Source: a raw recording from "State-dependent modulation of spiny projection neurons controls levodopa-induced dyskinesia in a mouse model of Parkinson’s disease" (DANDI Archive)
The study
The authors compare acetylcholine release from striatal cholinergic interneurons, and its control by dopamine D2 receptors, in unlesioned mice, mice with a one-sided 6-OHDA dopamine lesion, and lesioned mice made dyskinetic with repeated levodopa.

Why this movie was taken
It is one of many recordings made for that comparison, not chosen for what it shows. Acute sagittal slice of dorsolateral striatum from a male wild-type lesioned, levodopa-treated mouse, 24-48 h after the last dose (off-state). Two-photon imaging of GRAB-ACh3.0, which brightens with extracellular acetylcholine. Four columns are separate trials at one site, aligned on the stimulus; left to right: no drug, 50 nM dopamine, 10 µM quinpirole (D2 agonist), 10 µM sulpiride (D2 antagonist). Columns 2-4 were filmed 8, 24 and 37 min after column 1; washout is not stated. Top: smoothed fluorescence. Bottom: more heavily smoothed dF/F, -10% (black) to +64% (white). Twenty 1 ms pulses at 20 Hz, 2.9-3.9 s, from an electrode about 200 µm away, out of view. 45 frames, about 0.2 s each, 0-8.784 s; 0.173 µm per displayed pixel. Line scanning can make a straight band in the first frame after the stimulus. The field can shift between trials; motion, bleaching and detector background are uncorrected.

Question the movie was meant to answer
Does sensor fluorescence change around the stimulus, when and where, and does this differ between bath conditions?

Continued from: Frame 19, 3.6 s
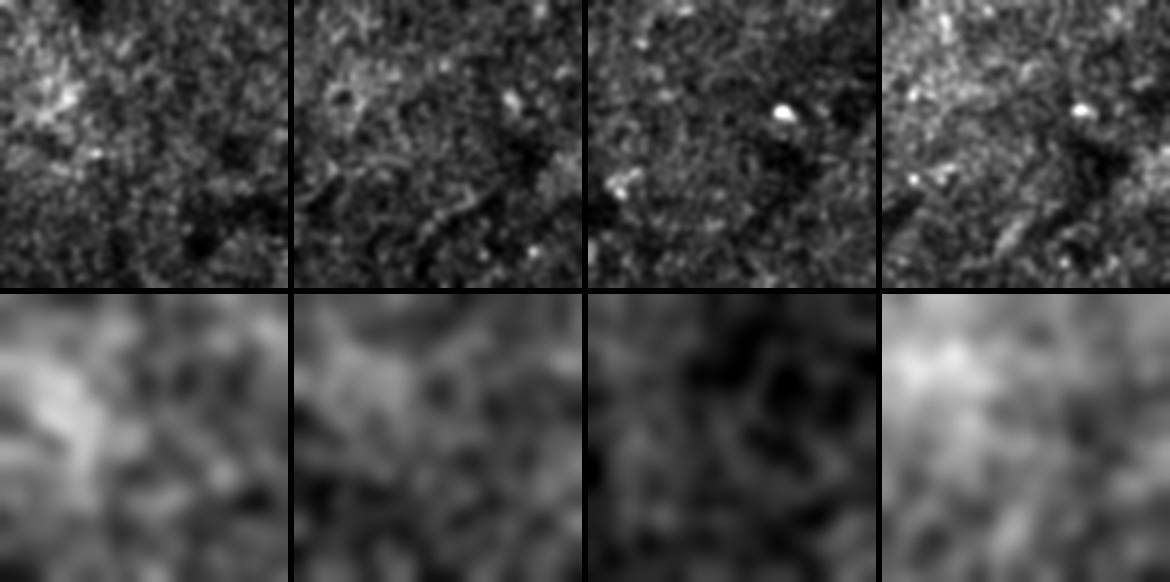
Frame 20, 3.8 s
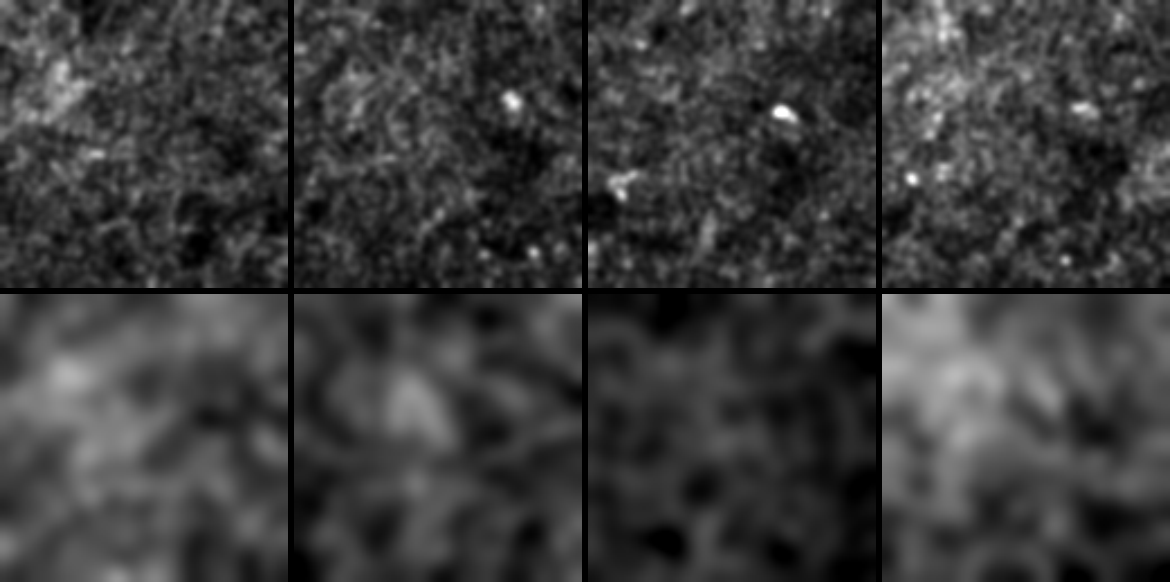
Acetylcholine continues to fall as the last pulses arrive, so late output from the cholinergic axons does not match clearance and sensor unbinding. No drug and sulpiride have reached the same mean dF/F, about 14%. Under sulpiride the hotspot is still the brighter of the two, but the neuropil around and beyond the dark area has dropped further. Without drug the hotspot has weakened most and the broader rise rather less. With no overall difference left, these trials give no support to release being better sustained by D2 blockade. The fade occurs even with D2 receptors blocked, so D2 feedback is unlikely to be its main cause; terminal depression or muscarinic autoreceptors fit better.

Quinpirole-treated neuropil stays near rest for a second frame, with its deepest gaps partly refilled, so those were probably flicker. The dopamine trial remains somewhat higher, supporting weaker restraint at 50 nM. Its new central dF/F patch lacks clear sensor brightening and is probably noise on a weak remaining response.

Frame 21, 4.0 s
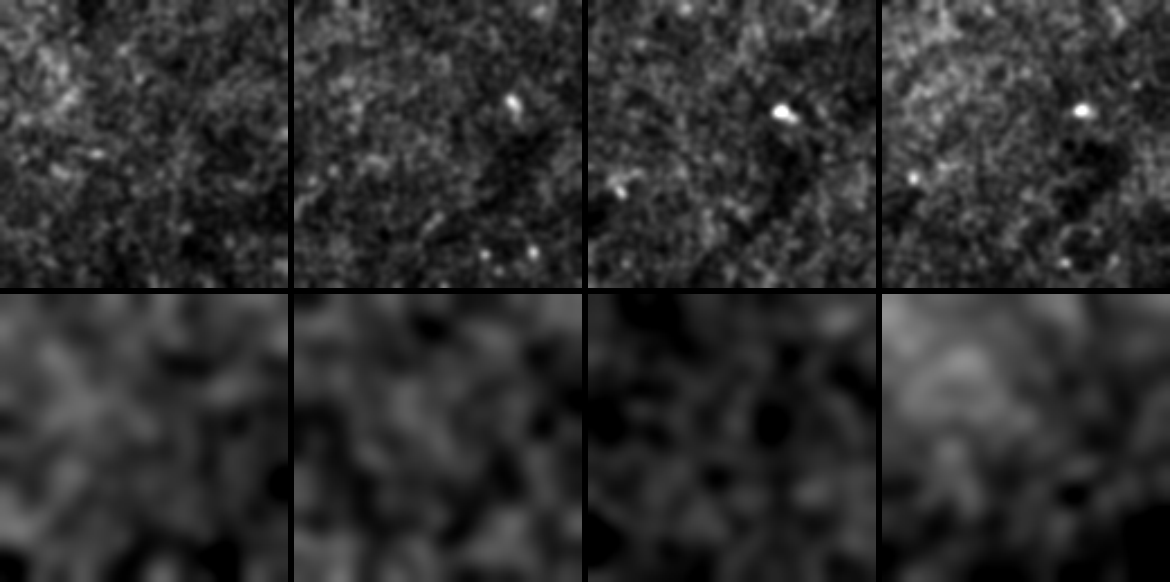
With the train just over, acetylcholine clearance is no longer opposed by pulses, and the remaining signal falls by more than half in one frame, to about 5% both without drug and under sulpiride. The no-drug hotspot has merged into a weak, broad rise. This proportionally faster fall suggests that the late pulses, though depressed, were still supplying some acetylcholine, with acetylcholinesterase and sensor unbinding now setting the decline.

Under sulpiride the hotspot region remains more clearly raised than without drug, but the neuropil around and beyond the dark area has reached or passed below rest, so the two trials do not differ overall. This uneven pattern fits a small movement or focus change on top of clearance better than D2 blockade prolonging the signal everywhere.

Dopamine's central patch has faded, as expected of noise, and its weak remaining rise now approaches no drug. Quinpirole stays near rest. Bright spots around a small dark centre in sulpiride, present since the start and placed similarly in dopamine, look like the outline of an unlabelled cell or vessel and support shared tissue.

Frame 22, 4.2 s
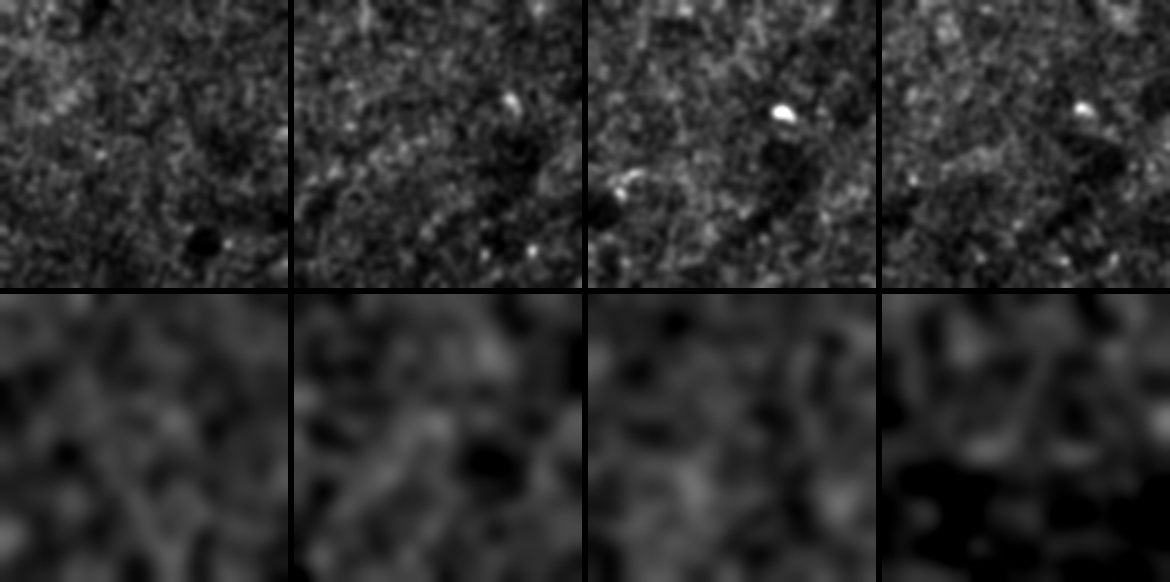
Acetylcholine signalling is subsiding, and the drug difference seen during the train has gone. No drug, dopamine and quinpirole all keep a faint rise of about 3%, while the sulpiride hotspot has collapsed to scattered weak patches. Without further pulses, acetylcholinesterase and sensor unbinding are probably returning the neuropil to rest, and nothing supports D2 blockade prolonging the signal.

Clearance alone does not explain sulpiride well, because the neuropil beyond the dark area has dropped 7 to 8% below baseline. A post-train pause in cholinergic firing could lower tonic acetylcholine, but this fall is abrupt and regional, so tissue movement or a focus shift is more likely. In dyskinetic mice off levodopa the stimulus-evoked pause was also absent (PMC12187130).

Quinpirole has risen by about 5 points across the whole field, more than its mean varied from frame to frame before the train. A little late release, for example from interneurons firing after the train, could do this, as could a focus change; one frame cannot decide.

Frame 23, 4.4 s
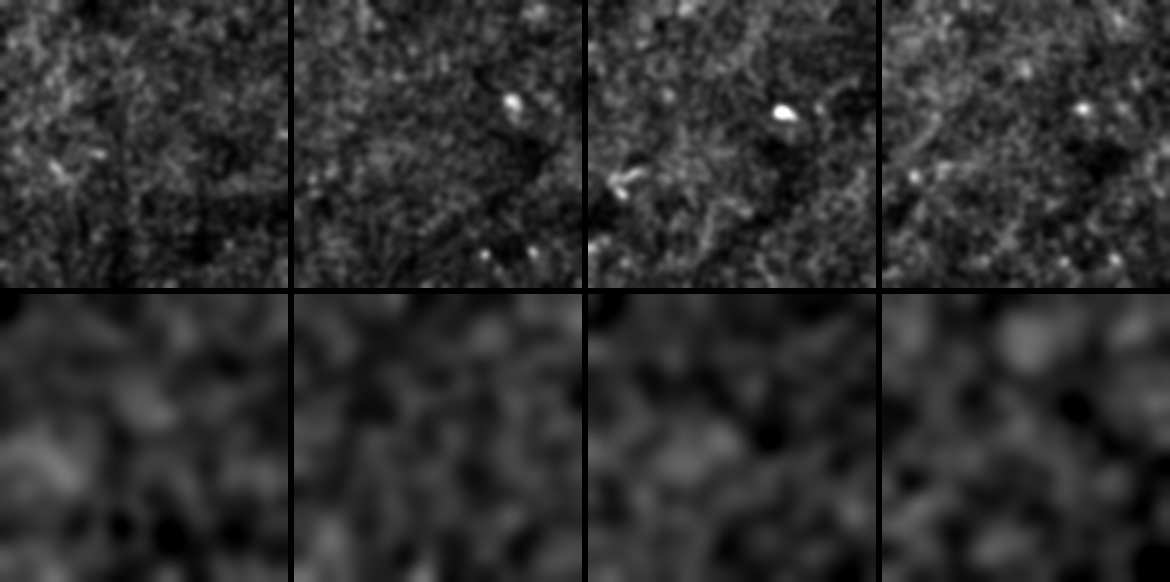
The neuropil is close to rest in all four conditions about half a second after the train, but it still sits 2 to 3% above baseline everywhere, so the last acetylcholine may not be fully cleared or a little is still being released. Under sulpiride, the below-baseline zone at 4.2 s has largely refilled within one frame. A post-train pause in cholinergic firing should lower acetylcholine for longer and recover more gradually, so that dip was most likely brief movement or a focus shift. This also makes the sudden hotspot collapse at 4.2 s less reliable as a measure of clearance speed under D2 blockade.

Dopamine-treated neuropil has a weak, uniform rise, and quinpirole has lost part of its own, falling toward rest as a small late release would; a focus change could look the same. The two agonists cannot be separated here. No drug and sulpiride each show a new local dF/F patch. Beneath the no-drug one the sensor brightens by about a quarter, at a place that also responded strongly to the train, so a small spontaneous release is possible.

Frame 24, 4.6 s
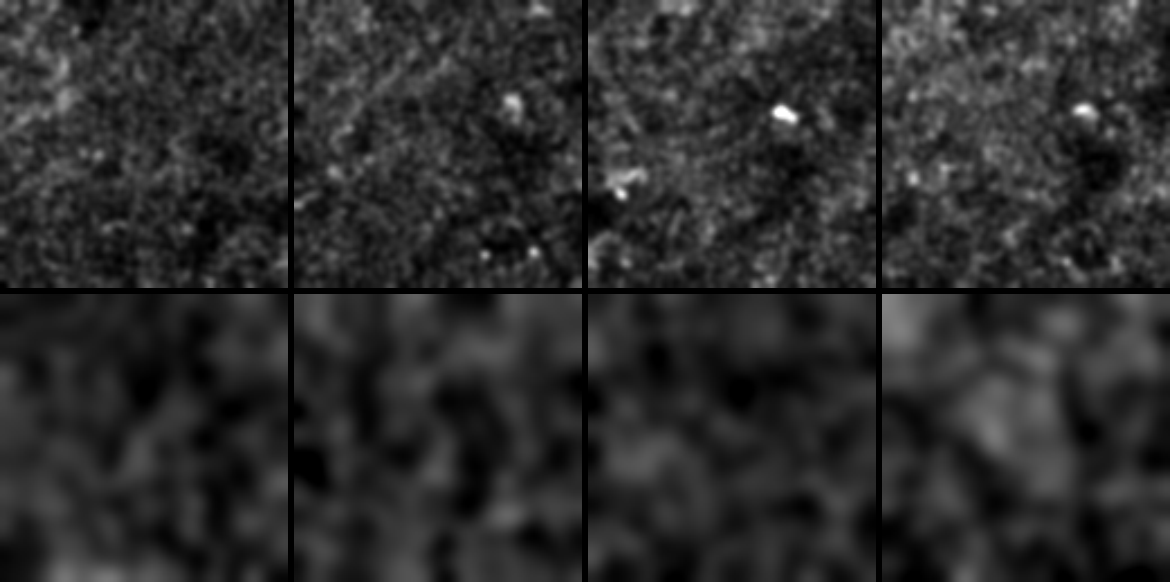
The neuropil is back near rest without drug and in both agonist trials, while sulpiride has regained a modest dF/F rise in mid-field and near the hotspot. With no pulses driving release, that could be a slowly clearing remnant hidden by the probable movement at 4.2 s, or renewed firing of cholinergic axons freed from D2 restraint. However, its parts only partly overlap the weak patches of 4.4 s and the mean dF/F is only about 4%, so fluctuation or refocusing is at least as likely. Persistence is needed before it makes a case for a prolonged signal.

The no-drug patch of 4.4 s has faded within one frame. That does not exclude release, because single-pulse sensor responses in this preparation fade nearly as fast, but a lone patch of this size could still be noise. Quinpirole has returned to rest over two frames, a course that fits either a small late release clearing or a brief focus change. The spots around a dark centre remain in sulpiride, with similarly arranged spots in dopamine, as expected of one fixed structure.

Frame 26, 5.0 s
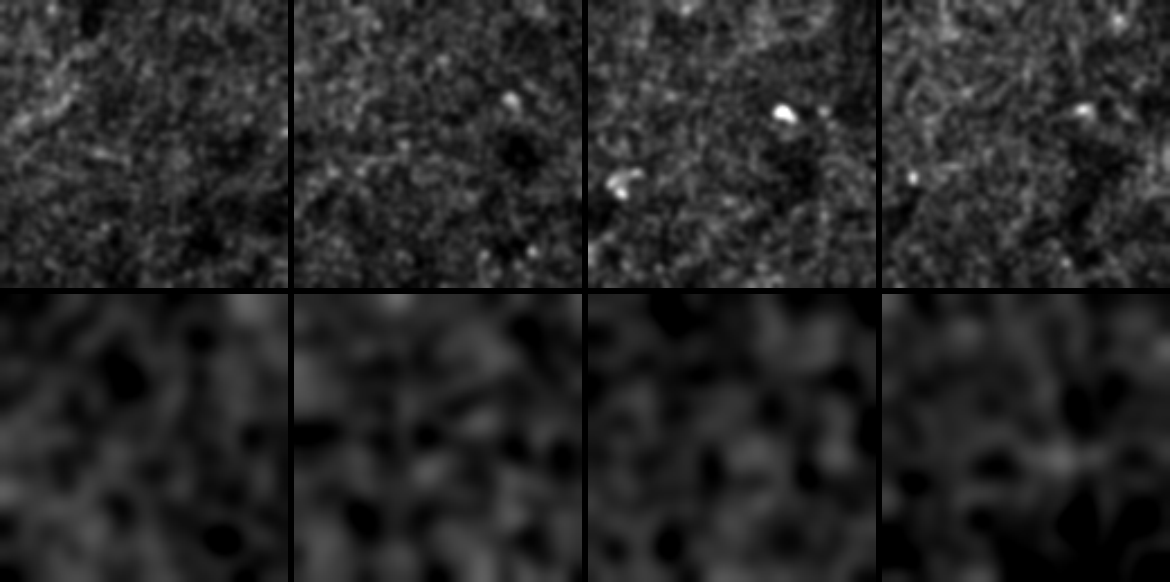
The neuropil is at rest without drug and in both agonist trials about 1.1 s after the train, and the mid-field rise under sulpiride has not lasted. It weakened by 4.8 s, with its strongest part shifted, and is lost by 5.0 s apart from a small patch beside the dark area. A fade over 0.4 s could fit the last acetylcholine being cleared and leaving the sensor.

The lower sulpiride neuropil has again dropped below baseline, by up to 8% at the far corner, while its upper part stays near rest. A pause in cholinergic firing should lower acetylcholine more evenly, and the same corner dipped at 4.0 and 4.2 s, so a recurring small movement or focus shift is more likely, even though the dark area and the spots around the dark centre are still in place. Late sulpiride values therefore cannot show whether D2 blockade prolongs the signal.

Quinpirole has a few faint patches near its dark area, within the usual flicker. No condition shows renewed release, so the evidence for D2 control remains the response during the train.

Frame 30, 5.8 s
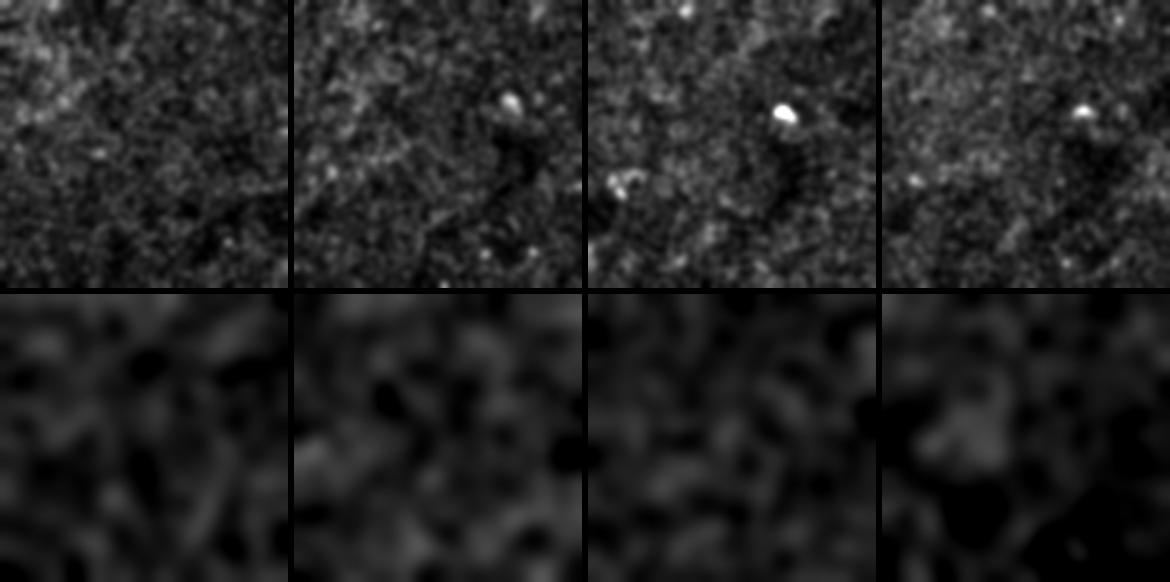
Cholinergic axons show no renewed release without drug or with either agonist up to 1.9 s after the train. A small no-drug dF/F patch at 5.6 s is gone by 5.8 s. Neuropil without drug and in quinpirole has sunk 2 to 3% below baseline, while dopamine sits at rest.

Under sulpiride the neuropil is now below baseline nearly everywhere, by about 5% on average and most at the far corner beyond the dark area, so this is no longer the brief, local dip of 4.2 s. A long pause in cholinergic firing could lower tonic acetylcholine, but a milder decline is shared by the no-drug and quinpirole trials, which points to bleaching, with slow focus drift adding to the sulpiride loss. The pause is not excluded.

A weak sulpiride patch roughly 12 µm across has appeared at 5.8 s on the other side of the dark area. Spontaneous release freed from D2 restraint is possible, but the sensor brightens little there and the patch is within earlier flicker.

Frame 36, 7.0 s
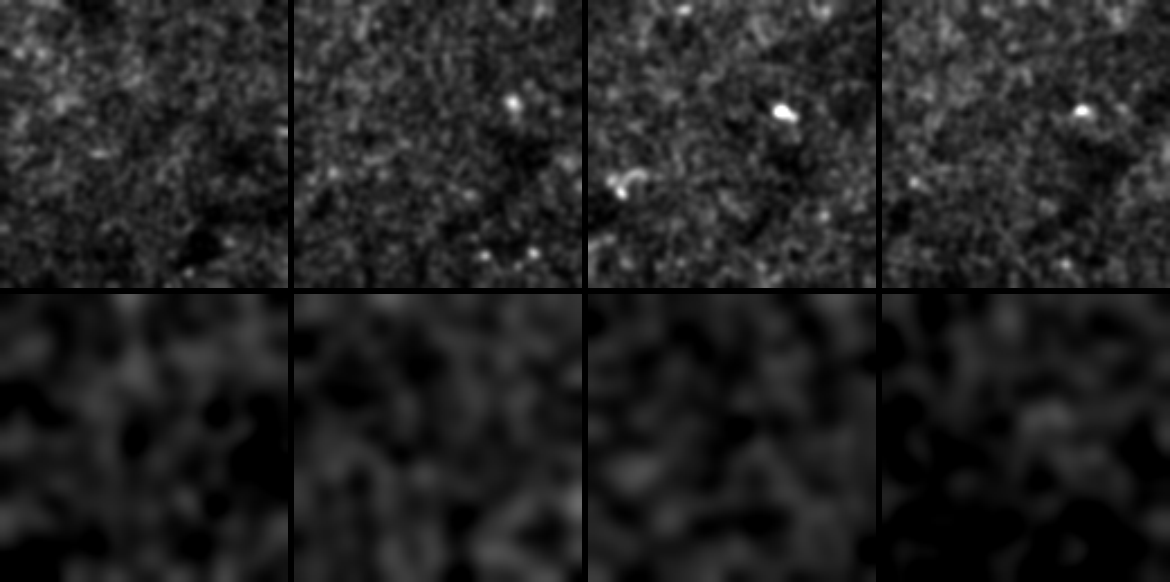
Cholinergic axons stay quiet through 7.0 s, 3.1 s after the train, with no convincing renewed release in any bath condition. The sulpiride patch of 5.8 s was gone by 6.0 s and was weak enough to be noise. A brighter one at 6.6 s fades over the next frame, but it lies beside a compact spot that blurs at the same moment, so movement is as likely as release. A faint no-drug rise at 6.2 s stays near earlier flicker.

Sulpiride-treated neuropil remains below baseline throughout, by 5 to 6%, and no drug and quinpirole by 2 to 4%. A pause in cholinergic firing is unlikely: in dyskinetic mice off levodopa the stimulus-evoked pause was absent (PMC12187130), and this loss is long and shared. Bleaching fits, with extra focus drift under sulpiride. Dopamine's lower neuropil was slightly raised from 6.0 to 6.8 s, but the strongest patch sits on fixed bright spots while that field drifts by about a quarter of a micrometre, so release is not established.

The no-drug trial shares part of its pattern of dark areas with dopamine but lacks the bright spots of the drug trials, so it probably views the same site at a slightly different depth.

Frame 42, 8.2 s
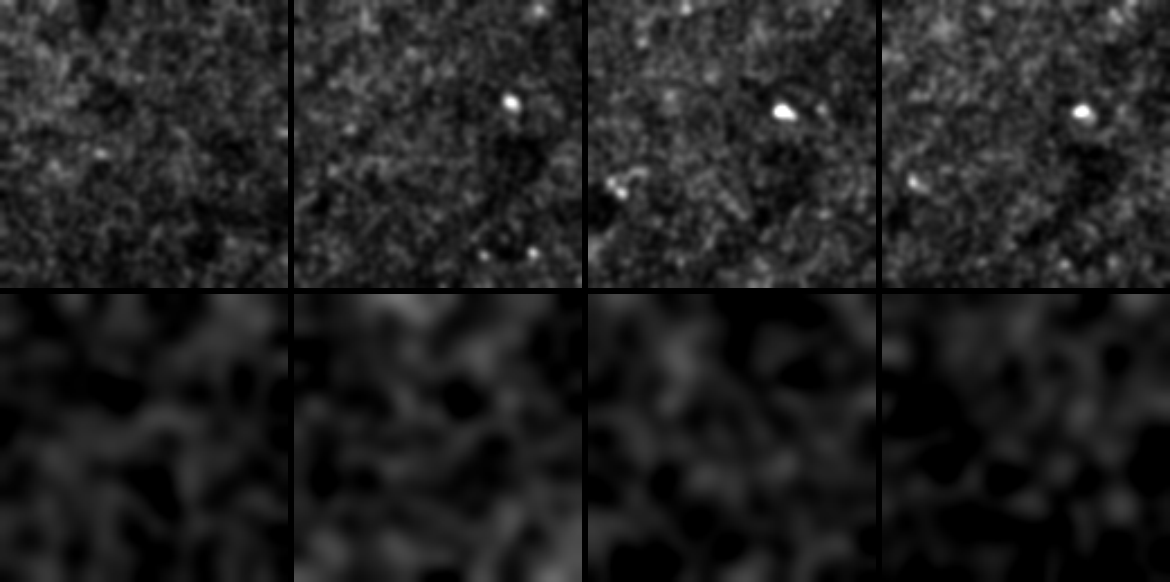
Cholinergic axons stay quiet through 8.2 s, 4.3 s after the train, and no bath condition shows a second phase of acetylcholine release. Without drug, dF/F patches appear at 7.4 s and, more strongly, in a corner of the field at 8.0 s, and each is gone or much reduced one frame later. Brief spontaneous release could look like this, but neither clearly exceeds the flicker, least of all at the border. Dopamine-treated neuropil keeps a faint, shifting unevenness that fits slow sideways drift of that field.

At 7.6 s a dopamine patch coincides with the compact bright spot. A small movement of that bright object could produce this without release.

Neuropil without drug and in quinpirole now sits 2 to 4% below baseline, and sulpiride 5 to 7% below across the field, deepest at 7.8 s. A decline shared by three bath conditions is best explained by bleaching, with focus drift adding to sulpiride, though lower tonic acetylcholine cannot be fully excluded. The evidence for D2 restraint therefore still rests on release during the train.

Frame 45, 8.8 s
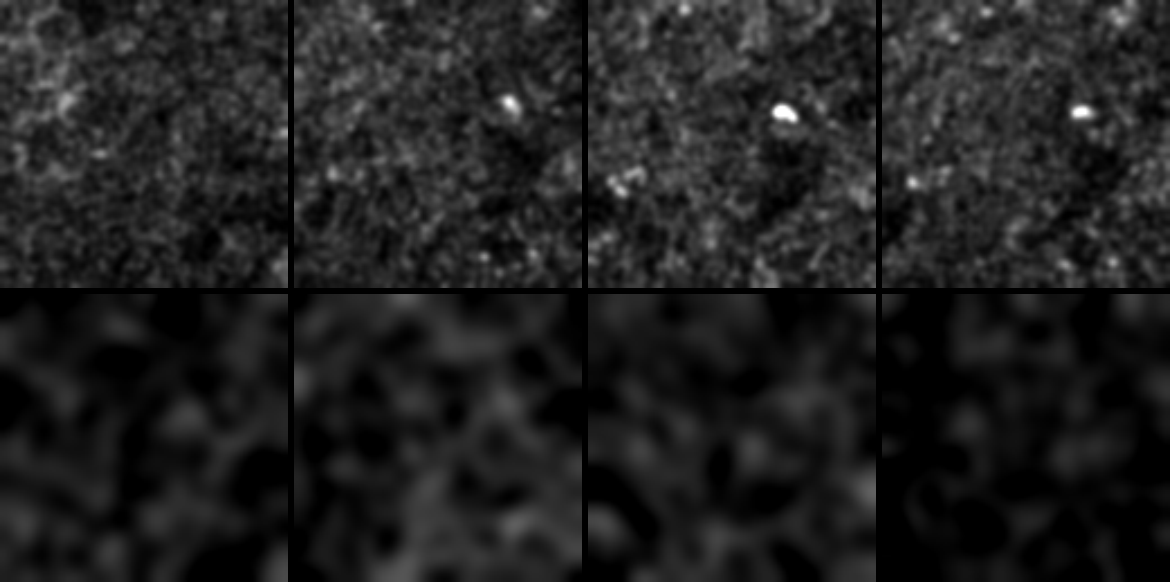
Cholinergic axons stay quiet to the end of the recording, 4.9 s after the train, with no second phase of acetylcholine release in any bath condition. The trials end below baseline: about 3 to 4% without drug and in quinpirole, 7% under sulpiride and only about 1% in dopamine, whose lower neuropil stays faintly raised. D2 control of tonic acetylcholine would predict the reverse, lower with dopamine and higher with sulpiride, so bleaching in all trials, modified by slow drift in dopamine and sulpiride, fits better.

Across the movie, evoked release was brief, faded before the train ended, and was smaller with dopamine and quinpirole than with no drug or sulpiride. The first pulse already drove near-maximal signal without drug or with sulpiride, but almost none with quinpirole, where release built up over later pulses. This suggests that D2 receptors can still lower release probability after lesion and levodopa, with little D2 tone for sulpiride to lift. The response recovered in sulpiride, the last trial, so a simple decline of the slice does not explain the weaker agonist trials. One fixed-order series with unstated washout cannot prove it.

